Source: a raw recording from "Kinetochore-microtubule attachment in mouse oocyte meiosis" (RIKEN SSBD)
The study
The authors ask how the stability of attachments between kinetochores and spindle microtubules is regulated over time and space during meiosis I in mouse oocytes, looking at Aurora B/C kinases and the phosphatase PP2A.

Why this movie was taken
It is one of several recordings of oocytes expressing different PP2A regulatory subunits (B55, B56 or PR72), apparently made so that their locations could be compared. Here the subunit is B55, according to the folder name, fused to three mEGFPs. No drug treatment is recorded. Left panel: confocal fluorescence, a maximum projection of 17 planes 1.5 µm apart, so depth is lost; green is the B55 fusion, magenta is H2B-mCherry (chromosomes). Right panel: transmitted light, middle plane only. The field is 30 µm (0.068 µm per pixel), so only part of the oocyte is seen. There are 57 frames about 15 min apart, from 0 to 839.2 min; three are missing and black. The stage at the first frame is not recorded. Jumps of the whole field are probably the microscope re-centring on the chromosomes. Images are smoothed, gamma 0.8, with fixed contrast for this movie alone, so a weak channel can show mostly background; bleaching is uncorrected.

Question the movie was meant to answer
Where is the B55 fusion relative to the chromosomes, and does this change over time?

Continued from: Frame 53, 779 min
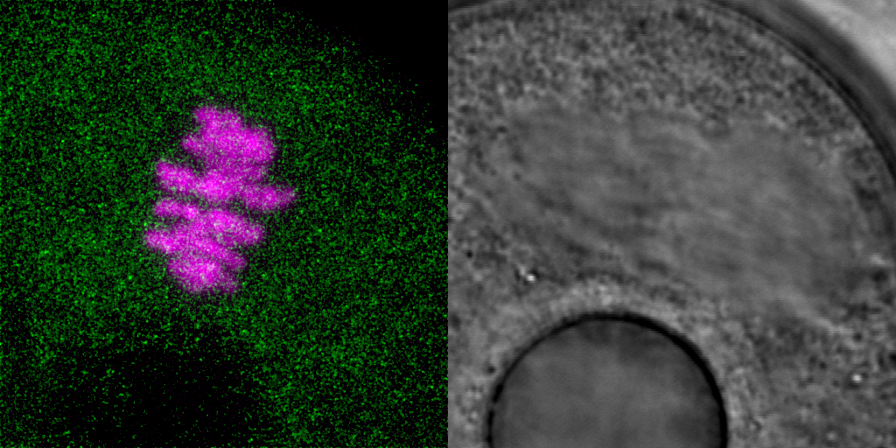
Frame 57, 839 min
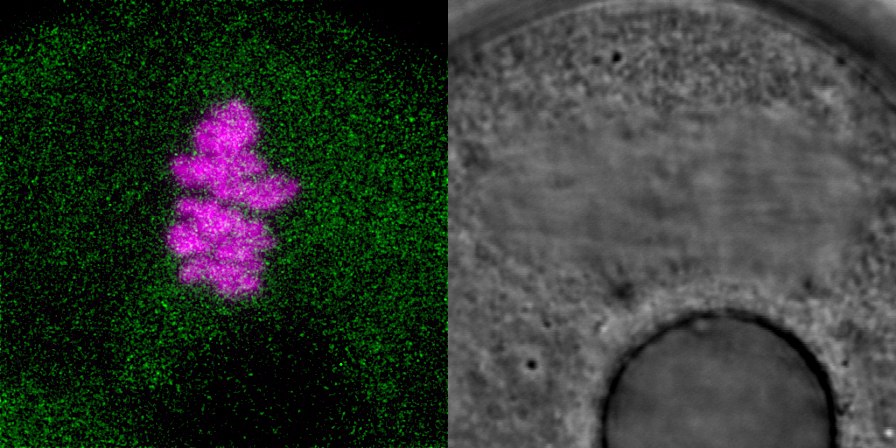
The oocyte still holds its chromosomes in a metaphase II plate as the recording ends, about four hours after the plate was tightest, so sustained arrest remains the best reading; no fertilisation or activation stimulus is recorded. The plate stays about 13 µm long, without separation of sisters into two groups.

Within it, chromosomes keep moving: the protruding rod has drawn in by 809 min, rods extend toward both poles at 824 min, and one or more extend toward a single pole again at 839 min. These reversals support oscillation of bi-oriented chromosomes, although spindle tilt could alter the outline. Streaks and plate turn together, keeping the spindle roughly parallel to the surface.

The B55 fusion becomes weaker on one side of the plate, falling by almost half over one spindle half while the other holds steady. Since the spindle extends both ways, uneven cytoplasm or tilt is likelier than pole-specific loss. Across both divisions, B55 loses its nuclear exclusion at envelope breakdown, briefly exceeds cytoplasmic levels in the former nuclear region, and never visibly concentrates on chromosomes or at kinetochores; faint signal could hide small pools.

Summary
This mouse oocyte completed meiosis I and then held in what looks like metaphase II. At 0 min an intact nucleus largely kept the B55 fusion out; by 30 min the envelope had broken down and B55 had flooded in, briefly exceeding its cytoplasmic level there. Bivalents were compact by 60–75 min, changed places until about 150 min, and were stretched along a bipolar spindle by 210–225 min, showing opposing pulls on homologues. Outliers moved in and out, and a near-metaphase band at 300 min loosened at 330 min and narrowed again by 345 min, suggesting attachments were still being released and remade, probably with help from Aurora B/C. Homologues separated between 390 and 405 min, and by 435 min one set probably lay in a polar body. The retained chromosomes stayed in one compact cluster until 480 min, fitting interkinesis, scattered along a new spindle by 510 min, and formed a plate that was tightest at 599 min. Sisters had not separated by 839 min, consistent with normal metaphase II arrest. Spindles were inferred from transmitted light and chromosome movements.

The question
The B55 fusion is mainly cytoplasmic at every stage. It is low over the nucleus at 0 min. At 30 min it fills the former nuclear space, about 10–15% above cytoplasm and up to 1.5-fold in a crescent beside the chromatin; this surplus is gone by 60 min. It never visibly concentrates on chromosomes or at kinetochores, whether bivalents are stretched (225 min), separating (405 min), scattered (510 min) or aligned again (839 min). It is often weaker in the spindle region, by about half in the anaphase midzone and more modestly in meiosis II. One B56 recording does show foci at bivalent ends and strong chromosome signal in meiosis II, so recruitment of that strength would have been visible; one PR72 recording shows none through meiosis I before anaphase. Strong B55 recruitment is therefore unlikely, but the signal falls to about a third by 360 min, depth is lost, and kinetochores and microtubules are unlabelled, so small pools could be missed. Fixed-cell staining elsewhere found B55α throughout the oocyte after breakdown, as here, but mainly nuclear before it (PMC5432312), unlike this fusion.

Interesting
First, the bivalents lost alignment at 330 min, 60–75 min before anaphase, and largely regained it within 15 min. Attachment correction may continue late in meiosis I; spindle tilt in that frame is an alternative. Confidence is low to moderate. Tracking labelled kinetochores in 3D, with and without Aurora B/C inhibition, would test it.

Second, the chromosomes spread to about 25 µm along the meiosis II spindle at 510 min, then gathered within about an hour. Parallel poleward scattering and congression in about 70 min are known from mouse oocytes (PMC6680117), so this looks normal; what drives it is uncertain here. Labelled microtubules and kinetochores, plus inhibition of kinesin-5 or chromosome motors, could separate the possibilities.

Third, the B55 fusion briefly overfills the nuclear region at breakdown, as in two other B55 oocytes and one B56 oocyte but not in one PR72 oocyte. Exclusion of organelles could concentrate soluble protein there, as proposed for tubulin in C. elegans oocytes (PMC11222656); binding to local structures is the alternative. The surplus is clear, its meaning uncertain. Free mEGFP in single planes, with and without nocodazole, would test it. The later dimming may include bleaching, but two other B55 oocytes brighten again in meiosis II, so bleaching alone does not set the level.

